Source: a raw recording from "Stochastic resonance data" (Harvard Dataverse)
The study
The authors patch-clamp isolated rabbit sinoatrial node (heart pacemaker) cells in perforated-patch current clamp, inject sine-wave or noise currents of different amplitudes, and image calcium, to examine the role of stochastic resonance in these cells.

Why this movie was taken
It is one of forty calcium recordings (20 or 30 s) made to compare each cell before and during noise; some may be repeat trials on one cell. No current is injected at 0-10 s (frames 1-250, the baseline); 12.5 pA white-noise current is injected at 10-20 s (frames 251-500). No drug is listed. Left: calcium indicator fluorescence (dye not recorded), grey. Right: the same field as smoothed dF/F, black 0 to white 0.51, relative to each pixel's slowly varying 25th percentile, so values are only relative; movement or focus shifts also show here. 500 frames of 40 ms, each averaging 4 camera frames (100/s, inferred), binned 2x2, which limits fast or fine detail; the stack may also have been filtered in time. Pixel size unknown; voltage not shown. Other cells or debris may be in view, and nothing labels the patched cell. Straight steps or fine grids in the background are probably camera artefacts.

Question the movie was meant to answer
Does calcium activity in the cell differ between the baseline and the noise period, and if so, how and where?

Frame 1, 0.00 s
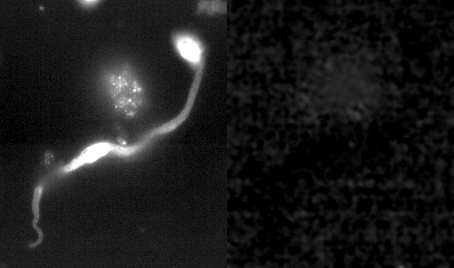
The elongated cell running diagonally through the field is probably the sinoatrial node pacemaker cell under study: its thin, winding processes and swollen middle, where the nucleus probably lies, fit a spindle-shaped nodal cell. The bright, rounded body at its upper end could be part of the same cell or a second cell attached to it. The round cell beside it holds its dye in puncta, suggesting indicator trapped in organelles or a damaged cell.

In working pacemaker cells, ryanodine receptors on the sarcoplasmic reticulum release calcium locally during diastole. Sodium-calcium exchange turns this into inward current which, with HCN and calcium channel currents, brings the membrane to threshold. The action potential then triggers a cell-wide calcium transient, and SERCA refills the store. Some isolated nodal cells stay silent or fire irregularly; the experiment asks whether weak noise current changes calcium activity, perhaps by carrying subthreshold fluctuations over threshold.

No current is injected yet. The elongated cell is at its low calcium level, since its dF/F is as dark as or darker than the background, with no transient or clear local release. Its strong raw fluorescence reflects dye loading and thickness as well as calcium. The faint dF/F haze around the punctate cell is diffuse, so drift or out-of-focus light could explain it. One frame cannot separate a dormant cell from one between beats.

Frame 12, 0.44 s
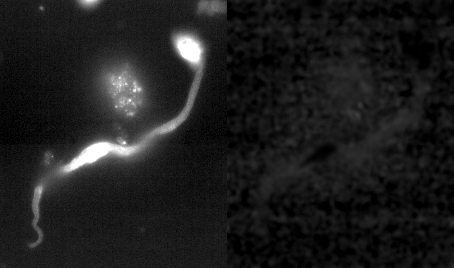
The elongated cell is starting to raise its cytosolic calcium, with no injected current. It stays at its low level until about 0.36 s, when a faint rise may appear in the process leading to the upper body. By 0.44 s, dF/F is weakly raised along the processes on both sides of the swollen middle. Appearing over this much of the cell within about 0.1 s fits the foot of an action potential-triggered transient, with L-type calcium entry opening ryanodine receptors along the cell. A slower diastolic release or a small focus shift remains possible until the signal grows, and voltage is not shown.

The swollen middle and the upper body stay dark. In the middle, calcium may reach the nucleus late by diffusion, but both regions are so bright in raw fluorescence that detector saturation could hide a rise. The haze around the punctate cell persists without a pulse, which supports drift or stray light rather than signalling.

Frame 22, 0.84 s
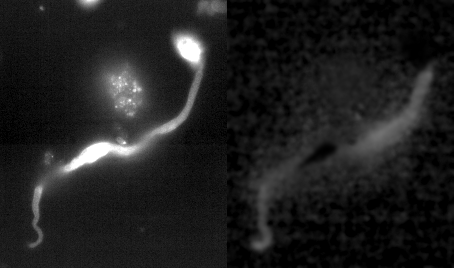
The elongated cell has fired a spontaneous, cell-wide calcium transient, so it is active without injected current. From the faint foot at 0.44 s, dF/F is strongly raised along both processes by 0.52 s, and both reach half their peak within the same 40 ms frame. That near-synchrony favours an action potential opening L-type channels and, through them, ryanodine receptors along the cell, over a slow calcium wave or a focus shift. Calcium stays high until about 0.64 s, then falls more slowly than it rose and is still slightly raised at 0.84 s, as expected while SERCA refills the store and sodium-calcium exchange extrudes calcium. The upper process and far tip keep the clearest residual signal, perhaps through slower local removal or less dilution by out-of-focus light.

The swollen middle stays black with sharp edges throughout, so saturation explains it better than delayed nuclear entry; its readable edge rises by about a quarter with the beat. The upper body is saturated in its core too, but its readable edge changes by less than 1%, so it probably does not share this transient. The punctate cell shows no comparable transient.

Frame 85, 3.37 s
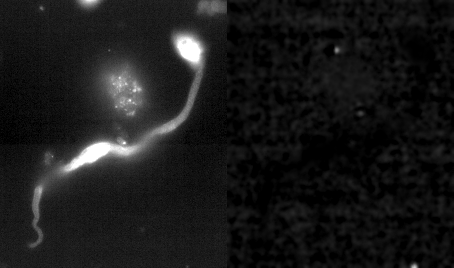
The elongated cell has cleared its calcium and then stayed without a full beat, so its baseline firing is slow or irregular rather than a steady fast rhythm. The signal still present in both processes at 0.84 s has fallen to about 2% by 1.28 s and is gone by about 1.5 s, consistent with SERCA and sodium-calcium exchange completing removal. No second transient occurs before 3.37 s.

Regularly beating isolated rabbit nodal cells in one study had cycles near 0.4 s (PMC3695077), so this pause is long. Diastolic depolarisation is probably failing to reach threshold. The cell is not entirely quiet: from about 2.2 s a very weak, slow rise builds, peaks near 3.0 s at roughly 2.4% at the bend and 1-2% elsewhere, and fades by about 3.4-3.5 s. It could be weak, poorly synchronised ryanodine-receptor release, or a small depolarisation that failed, although a slow focus or light change is not excluded for so small a signal. The paired bright and dark spot at the punctate cell suggests slight displacement, not calcium release.

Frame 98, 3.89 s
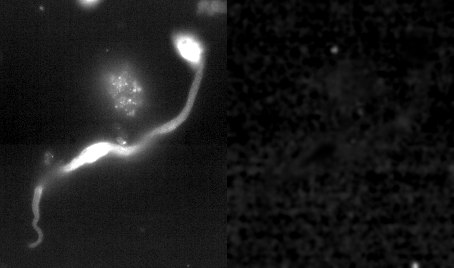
The elongated cell is probably starting a second spontaneous calcium transient, about 3.4 s after the foot of the first and still without injected current. A small rise builds over roughly 0.15-0.2 s, from near 1% at 3.73 s to 2-3% along both processes and about 4% at the bend of the upper process at 3.89 s. The saturated middle now stands out as a dark shape against this haze, as it did at the first foot.

A gradual rise before the steep phase fits late diastole, when local ryanodine-receptor releases and the depolarisation they feed through sodium-calcium exchange grow towards threshold. In other rabbit nodal cells, summed local releases do raise whole-cell calcium in late diastole (PMC3695077). Slow early L-type entry at the start of the action potential would look much the same. The bend is slightly ahead, more than its brightness in the first beat predicts, so local release there is possible but not shown. The signal is barely above background, so a small focus or light change is not excluded until it grows. The punctate cell's haze only fluctuates.

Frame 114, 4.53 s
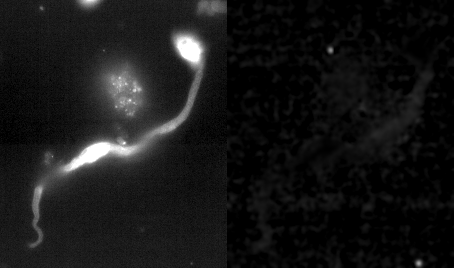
The elongated cell has completed a second spontaneous, cell-wide calcium transient, confirming that the faint rise at 3.89 s was its foot. By 4.01 s dF/F is strongly raised along both processes with no resolvable front, as expected if an action potential opened L-type channels and ryanodine receptors almost together. Calcium stays high at 4.09 s, then falls through 4.21 and 4.33 s to a trace at 4.53 s, consistent with SERCA reuptake and sodium-calcium exchange.

Its similar extent and time course to the first transient suggest that each beat, once triggered, is full-sized. The slow step is probably reaching threshold: the two feet are about 3.4 s apart, although two beats cannot establish a rhythm. The segment from the middle to the bend is brightest at the peak and slow to fade. All parts reach half their peak within one 40 ms frame, so the steep rise does not spread visibly from the bend, but the slight lead there at the foot leaves a small local release before threshold possible. The punctate cell again does not take part.

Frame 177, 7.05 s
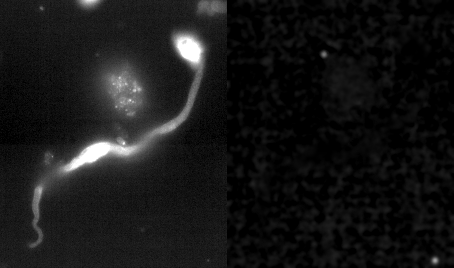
The elongated cell has cleared its second transient and returned to a long diastole, still without injected current. The trace left in its processes at 4.53 s is nearly gone by 4.97 s, a removal time like the first beat's and consistent with SERCA reuptake and sodium-calcium exchange. No full transient occurs through 7.05 s, about 3.2 s after the second foot, so the pause already approaches the earlier 3.4 s interval.

The cell does make a small calcium rise that fails to become a beat. It builds from about 6.4 s, peaks near 6.8 s at about 4.5% at the bend and 2-3% along the rest of both processes, less than a tenth of a full transient, and has mostly faded by 7.05 s. The slow rise and fall over about half a second, largest at the bend, fit loosely synchronised ryanodine-receptor release that raised exchanger current without reaching threshold. A small depolarisation opening a few calcium channels would look similar, and voltage is not shown. The matching background does not rise, which argues against a light change. The punctate cell's haze persists without a pulse.

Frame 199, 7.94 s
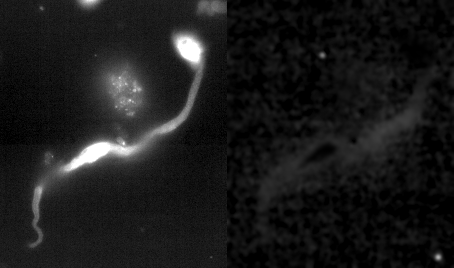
The elongated cell is probably starting a third spontaneous transient, about 4 s after the foot of the second and still before any current is injected. Its processes stay at the low calcium level from about 7.2 to 7.7 s. The bend of the upper process then rises first, to about 2.5% at 7.78 s and 4.3% at 7.82 s, while the rest of the cell is still at 0-2.5%. The bend holds that level until 7.90 s as the other parts catch up, and by 7.94 s dF/F is raised on both sides of the saturated middle, by 5-9%.

A local rise about 0.1 s ahead of the rest is what diastolic ryanodine-receptor release near the bend would produce, adding exchanger current shortly before threshold. One such lead does not prove that it triggers the beat, because a depolarisation already under way could also promote release there. The later rise over the whole cell again fits an action potential recruiting L-type channels and ryanodine receptors. The return to low calcium after 7.05 s shows that the failed rise near 6.8 s was not a continuous ramp to this beat. If confirmed, intervals of about 3.4 and 4 s suggest slow, somewhat variable approaches to threshold.

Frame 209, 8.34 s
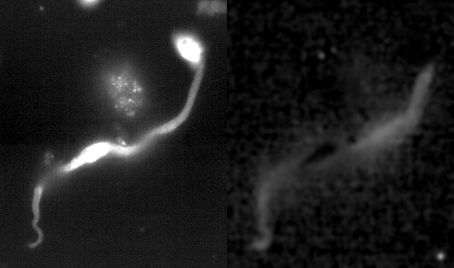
The elongated cell has completed a third spontaneous, cell-wide calcium transient, confirming 7.94 s as its foot. By 8.02 s calcium is high along both processes out to the far tip, with no resolvable front, which again fits an action potential recruiting L-type channels and ryanodine receptors together. It stays high at 8.06 s and falls steadily from 8.14 s to a weak remainder at 8.34 s, consistent with SERCA reuptake and sodium-calcium exchange. The segment toward the bend is again brightest.

Haze around the saturated middle rises and falls with the beat, so the middle probably takes part, although scattered light from the processes could contribute. The upper body shows no such halo, weak evidence that it is a separate or unresponsive cell.

Intervals of about 3.4 and 4 s make slow, variable firing the baseline. A next beat near 11.3-12 s would therefore be expected even without noise, and alone would not show a noise effect.

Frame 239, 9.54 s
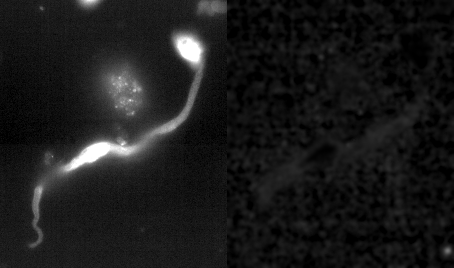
The elongated cell is probably starting a fourth spontaneous transient, only about 1.6 s after the foot of the third and still before current injection. It clears the third beat to a trace by 8.54 s and nearly to background by 8.74 s, consistent with SERCA reuptake and sodium-calcium exchange, then stays low through 9.34 s. Calcium then climbs steadily along both processes for about 0.2 s, to 3-6% at 9.54 s, clearest between the middle and the bend. Fading transients instead linger in the outer parts, so this looks like a foot rather than the tail of a missed beat. A small event that fails to grow remains possible.

The gradual climb over most of the cell, with no clear local lead, fits late diastolic calcium release and depolarisation growing together towards threshold, although slow early L-type entry would look similar. If confirmed, the baseline is more irregular than I described, and the 11.3-12 s expectation for the next beat no longer holds. Why diastolic depolarisation reached threshold sooner this time is not shown. A short interval during noise would not by itself show a noise effect.

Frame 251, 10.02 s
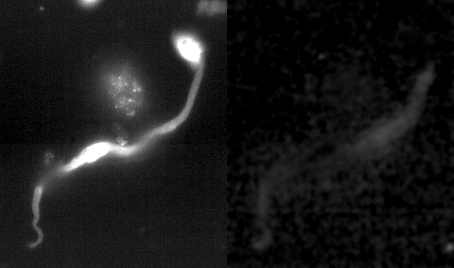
The elongated cell has completed a fourth spontaneous, cell-wide calcium transient, confirming 9.54 s as its foot and showing that the short interval of about 1.6 s was real. Calcium is high along both processes out to the far tip by 9.62 s, again with no resolvable front, as expected if an action potential recruits L-type channels and ryanodine receptors together. It stays high at 9.70 s, then falls from 9.78 s to a weak remainder at 10.02 s. The strong signal suggests the store had largely refilled within 1.6 s, although the display limit could hide a modest difference from earlier beats.

The baseline therefore holds four detected beats, at intervals of about 3.4, 4 and 1.6 s. Noise current starts at 10 s, when this decay is nearly over, so neither the beat nor its decline can be credited to noise. The punctate cell and upper body still show no clear pulse.

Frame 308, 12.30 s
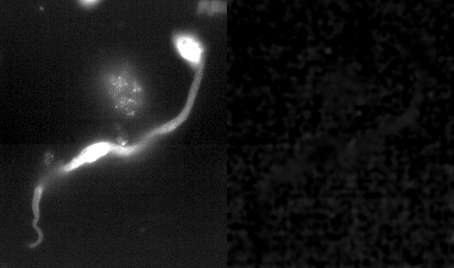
The elongated cell may be starting its first transient under noise current, about 2.8 s after its previous foot. It finishes clearing the fourth beat by about 10.5 s, consistent with SERCA reuptake and sodium-calcium exchange, and gives no full beat in the first two seconds of noise.

It does make a small calcium rise that fails. From about 11.1 s dF/F climbs along both processes together, peaks near 11.34 s at about 3-4% from the lower process to the bend, less than a tenth of a full beat, and is gone by about 11.6 s. Near-simultaneous appearance over so much of the cell fits a subthreshold depolarisation opening a few calcium channels, or loosely synchronised diastolic release. Noise current might have pushed the membrane that far, but the unstimulated cell also made such a rise near 6.8 s, more slowly and more strongly at the bend, so the cause is open.

By 12.30 s dF/F is again faintly raised around the saturated middle and along the segment to the bend, by about 2-4%. That matches earlier feet, but is no larger than the rise that just failed. Even if confirmed, 2.8 s lies within the baseline range of 1.6-4 s and shows no noise effect.

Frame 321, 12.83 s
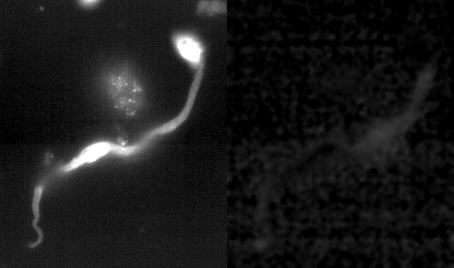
The elongated cell has completed its first cell-wide calcium transient under noise current, confirming 12.30 s as its foot. Calcium is high along both processes out to the far tip by 12.38 s, with no resolvable front, so an action potential again probably recruits L-type channels and ryanodine receptors together. It stays high at 12.46 s, then falls from 12.59 s to traces toward the bend, in the upper process and at the far tip by 12.83 s, consistent with SERCA reuptake and sodium-calcium exchange.

The extent, brightest segment and clearance time resemble the baseline beats, so noise has not visibly changed release or removal, although the display limit could hide a modest change in peak. Any effect is more likely to lie in when threshold is reached. A noise fluctuation might have triggered this beat, but without voltage it cannot be told from a spontaneous one, and the 2.8 s interval is ordinary for this cell. The punctate cell and upper body show no clear pulse.

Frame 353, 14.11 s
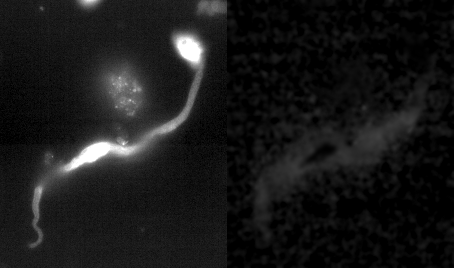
The elongated cell is probably starting its second transient under noise current, about 1.8 s after the foot of the first. It clears the previous beat to a trace toward the bend by 13.03 s, leaves a faint shoulder of about 2% until 13.4 s, and reaches background by about 13.5 s, as SERCA reuptake and sodium-calcium exchange finish. It then stays as dark as the background or darker through 13.91 s, with no calcium ramp or local release visible in that time.

By 14.11 s dF/F is raised on both sides of the saturated middle, toward the bend and into the lower process, and more weakly in the upper process and far tip, in proportion to the smaller signal those parts give in a full beat. Full beats outlast the 0.2 s since the cell was last dark, so this is a rising phase, most likely an action potential recruiting L-type channels and ryanodine receptors.

If it grows, this interval is shorter than the 2.8 s before it, but the unstimulated cell also managed 1.6 s. Noise may have helped it reach threshold, yet one short interval cannot show that.

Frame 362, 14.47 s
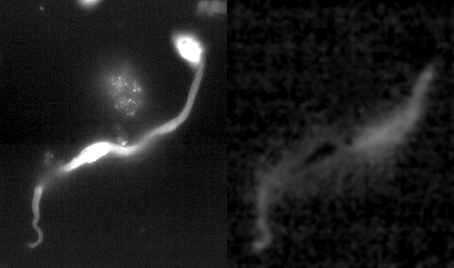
The elongated cell has completed its second cell-wide calcium transient under noise current, confirming 14.11 s as its foot. Calcium is already high from the far tip to the upper process by 14.19 s, with no resolvable front, so an action potential again probably recruits L-type channels and ryanodine receptors together. It stays high at 14.23 s, then falls from 14.27 s to a weak remainder at 14.47 s, clearest toward the bend, in the upper process and at the far tip. That matches earlier decays and gives no sign that noise alters SERCA reuptake or sodium-calcium exchange.

The strong release suggests the store largely refills within 1.8 s, though the brightest segment reaches the display limit. This is the first interval lying wholly within the noise period, since the 2.8 s one began before it. Two beats in about 4.5 s of noise, against four in 10 s of baseline, show no clear rate change yet. The punctate cell and upper body show no clear pulse.

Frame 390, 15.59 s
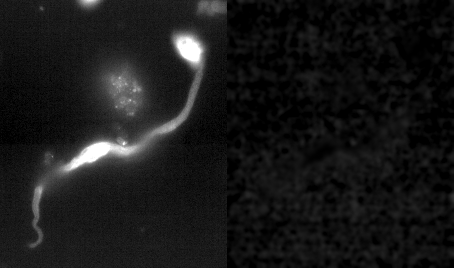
The elongated cell has cleared its second noise-period beat and may be starting a third. Calcium falls to a trace toward the bend and in the upper process by 14.67-14.83 s and to background by 15.03 s, a removal time like the earlier beats', consistent with unchanged SERCA reuptake and sodium-calcium exchange. Both processes then stay low through 15.39 s, with no calcium ramp or clear local release.

By 15.59 s, the saturated middle stands out against a very faint haze that extends toward the bend, as at earlier feet. This could be the first calcium entry of an action potential, but the surrounding field is slightly brighter too, so a light or focus change, or a small rise that fails like the one at 6.65 s, is equally plausible.

If it grows, the interval will be about 1.5 s, close to the shortest baseline interval of 1.6 s. Two short intervals in a row would be new for this cell and would hint that noise helps it reach threshold, without proving it.

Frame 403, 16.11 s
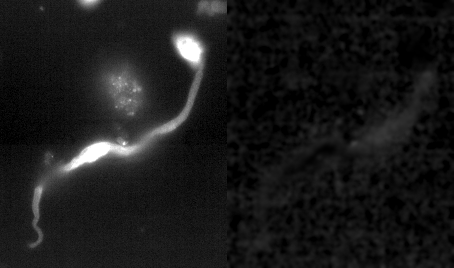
The elongated cell has completed its third cell-wide calcium transient under noise current, confirming 15.59 s as its foot. Calcium is high from the far tip to the upper process by 15.67 s, with no resolvable front, so an action potential again probably recruits L-type channels and ryanodine receptors together. It peaks near 15.71 s, then falls from 15.87 s to a trace toward the bend and in the upper process by 16.11 s, consistent with ongoing SERCA reuptake and sodium-calcium exchange.

This transient is the shortest so far, lasting about 0.25 s at half height against 0.27-0.33 s at baseline. It is also slightly larger between the middle and the bend, about 73% against 59-66%, though not at the far tip. A briefer action potential after a short diastole, or faster reuptake, could shorten it. The shortest baseline beat also followed a short interval, so this may reflect rate rather than noise itself.

Intervals ending in noise are now about 2.8, 1.8 and 1.5 s, against 3.4, 4 and 1.6 s at baseline. Noise may be helping the cell reach threshold sooner, but firing had already quickened before noise began, so spontaneous variation remains plausible.

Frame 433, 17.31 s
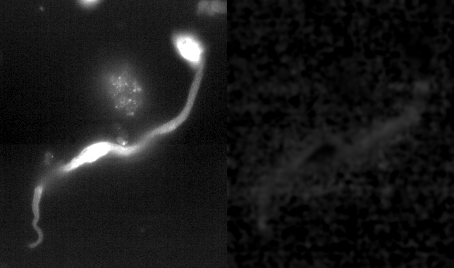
The elongated cell is probably starting its fourth transient under noise current, about 1.7 s after the foot of the third. It clears the previous beat to about 1-2% by 16.31 s and fully by about 16.7 s, consistent with SERCA reuptake and sodium-calcium exchange. Both processes then stay as dark as the background or darker through 17.11 s.

From 17.15 s calcium climbs gradually, and by 17.31 s dF/F is raised by 5-8% on both sides of the saturated middle, past the bend and into the lower process. This slow foot lasts about 0.15 s and appears along most of the cell together, with no local lead at the bend. It could be late diastolic release and depolarisation growing towards threshold, or the first L-type entry of a slowly rising action potential. Full beats outlast the 0.2 s since the cell was last dark, so this is a rising phase.

If it grows, the three intervals lying wholly within noise will be about 1.8, 1.5 and 1.7 s, shorter and more even than most at baseline. That strengthens the hint that noise helps the cell reach threshold. However, the 1.6 s interval before noise leaves spontaneous quickening possible.

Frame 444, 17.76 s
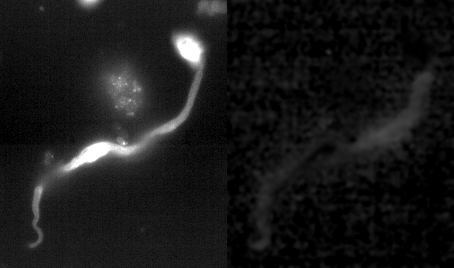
The elongated cell has completed its fourth cell-wide calcium transient under noise current, confirming 17.31 s as its foot. Calcium is high from the far tip to the upper process by 17.39 s, with no resolvable front, so an action potential again probably recruits L-type channels and ryanodine receptors together. It stays high at 17.47 s, then falls from 17.56 s to a weak remainder at 17.76 s, clearest toward the bend, in the upper process and at the far tip. SERCA reuptake and sodium-calcium exchange thus appear to keep pace at the shorter intervals, and the strong release again suggests a largely refilled store.

The three intervals wholly within noise are now about 1.8, 1.5 and 1.7 s, so a shift toward faster, more regular threshold crossing is plausible. Four beats in about 7.8 s, against four in 10 s of baseline, is still a small difference, and the quickening began with the 1.6 s interval before noise. The punctate cell and upper body show no clear pulse.

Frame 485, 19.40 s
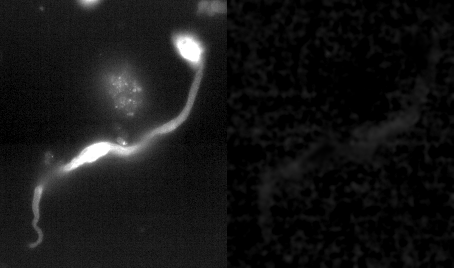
The elongated cell is probably starting its fifth transient under noise current, about 2.1 s after the foot of the fourth. It clears the previous beat to a trace by 18.04 s and nearly to background by 18.32 s, consistent with SERCA reuptake and sodium-calcium exchange.

A small rise then fails to become a beat. The bend creeps up from about 18.4 s to near 2% by 18.6 s; both processes rise together at 18.64 s and peak at about 2-3.5% near 18.68 s. Most of the cell fades within about 0.1 s, but the bend stays near 4% until 18.84 s and is gone by about 18.96 s. The brief cell-wide part fits a subthreshold depolarisation, and the longer signal at the bend fits local diastolic ryanodine-receptor release. Noise may have supplied the push, but that is not shown. The rise ends too early to have triggered the next beat directly.

From 19.32 s dF/F rises again and by 19.40 s is 3-6% along both processes, weakest at the far tip, as at earlier feet. If confirmed, noise will hold five beats against four at baseline, with intervals wholly within noise of 1.5-2.1 s: more even, but only slightly more frequent.

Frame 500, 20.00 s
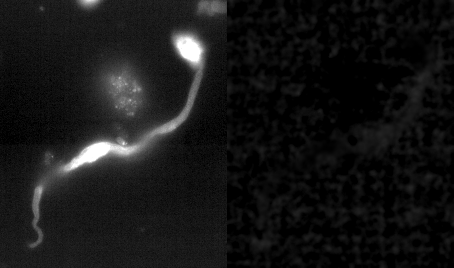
The elongated cell has completed its fifth cell-wide calcium transient under noise current, confirming 19.40 s as its foot. Calcium is high from the far tip to the upper process by 19.48 s, with no resolvable front, so an action potential again probably recruits L-type channels and ryanodine receptors together. It is still high at 19.60 s, then falls to a trace toward the bend and in the upper process by 20.00 s, as SERCA reuptake and sodium-calcium exchange remove it.

Noise thus holds five full beats against four at baseline. Intervals wholly within noise are about 1.5-2.1 s, against 1.6-4 s before. The same parts respond, but the transients are slightly briefer, 0.25-0.29 s at half height against 0.30-0.33 s for the first three baseline beats, and larger between the middle and the bend, about 69-74% against 59-60%. The fourth baseline beat, after a short interval, was already brief (0.27 s) and larger (66%), so these changes may follow rate or time rather than noise. Shorter intervals are expected if noise helps diastolic depolarisation reach threshold, but with so few beats and no voltage, spontaneous quickening is not excluded. The punctate cell and upper body show no clear pulse.

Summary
The elongated sinoatrial node cell fires slow, all-or-none beats, separated by pauses that contain small failed calcium rises. In such cells, HCN and calcium channel currents, ryanodine-receptor calcium release and sodium-calcium exchange are known to drive diastolic depolarisation. At threshold, an action potential opens L-type channels and recruits cell-wide release, then SERCA and the exchanger remove the calcium. The movie shows only the calcium side of this. Without injected current, the cell starts transients at about 0.44, 3.89, 7.94 and 9.54 s. Under noise it starts them at about 12.30, 14.11, 15.59, 17.31 and 19.40 s. Both processes reach half their peak within one 40 ms frame, which supports an action potential over a slow wave, and calcium mostly clears in 0.4-0.6 s. Most beats are preceded by a small rise of 2-8% over 0.1-0.2 s, as in the late diastolic calcium rise of other rabbit nodal cells (PMC3695077), although slow early calcium entry would look similar. Small rises that fail peak near 6.8 s at baseline and near 11.3 and 18.7 s under noise, with a fainter one near 3.0 s. The core of the swollen middle is saturated, and the punctate cell never shows a clear pulse.

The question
The movie answers this partly. Activity differs mainly in timing: the cell fires five beats during noise against four at baseline. Baseline intervals are about 3.4, 4.0 and 1.6 s. The interval spanning noise onset is about 2.8 s, and those wholly within noise are 1.8, 1.5, 1.7 and 2.1 s. Location does not differ: transients fill the same processes in both periods (compare 4.01, 8.02 and 9.62 s with 12.38, 14.19 and 19.48 s). Noise-period transients are slightly briefer (0.25-0.29 s at half height, against 0.30-0.33 s for the first three baseline beats) and larger between the middle and the bend (about 69-74% against 59-60%), but not at the far tip. The fourth baseline beat (0.27 s, 66%) already leans that way, so rate or time may explain both. Noise may have helped the cell reach threshold more regularly, but quickening began before noise, there are few beats and voltage is not shown. Three other recordings at this noise level vary: two cells silent at baseline fired during noise, one of them in a burst that outlasted it (586, 574), and one fired fewer full transients during noise than before (593).

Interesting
1. Firing quickened before noise, at 9.54 s. The cell may drift between slow and faster rhythms, or be recovering from earlier trials. The short interval is certain, its cause unknown. Longer baselines, sham periods and randomised noise timing with voltage recording would test this.

2. Failed rises reach only 2-5%, less than a tenth of a beat. The one near 6.8 s takes about half a second and is strongest at the bend; the one near 11.3 s appears along the cell together, and the one near 18.7 s combines a brief cell-wide rise with a longer signal at the bend. The bend also leads by about 0.1 s before the 7.94 s beat. I am fairly sure of the rises, but less sure that the bend is a local release site or that the cell-wide ones are subthreshold depolarisations. Small whole-cell calcium fluctuations with subthreshold voltage oscillations are known in guinea pig cells emerging from dormancy (PMC8063038). Simultaneous voltage, faster imaging and ryanodine would help.

3. Calcium rises along the upper process to the edge of the upper body, whose readable rim changes by less than 1% per beat while the rim of the middle changes by about 25-30%. The body could be a separate, uncoupled cell or an unresponsive part of this one. Its core is saturated, so confidence is moderate. Lower exposure, membrane and nuclear dyes, and dye injection through the pipette would test this.

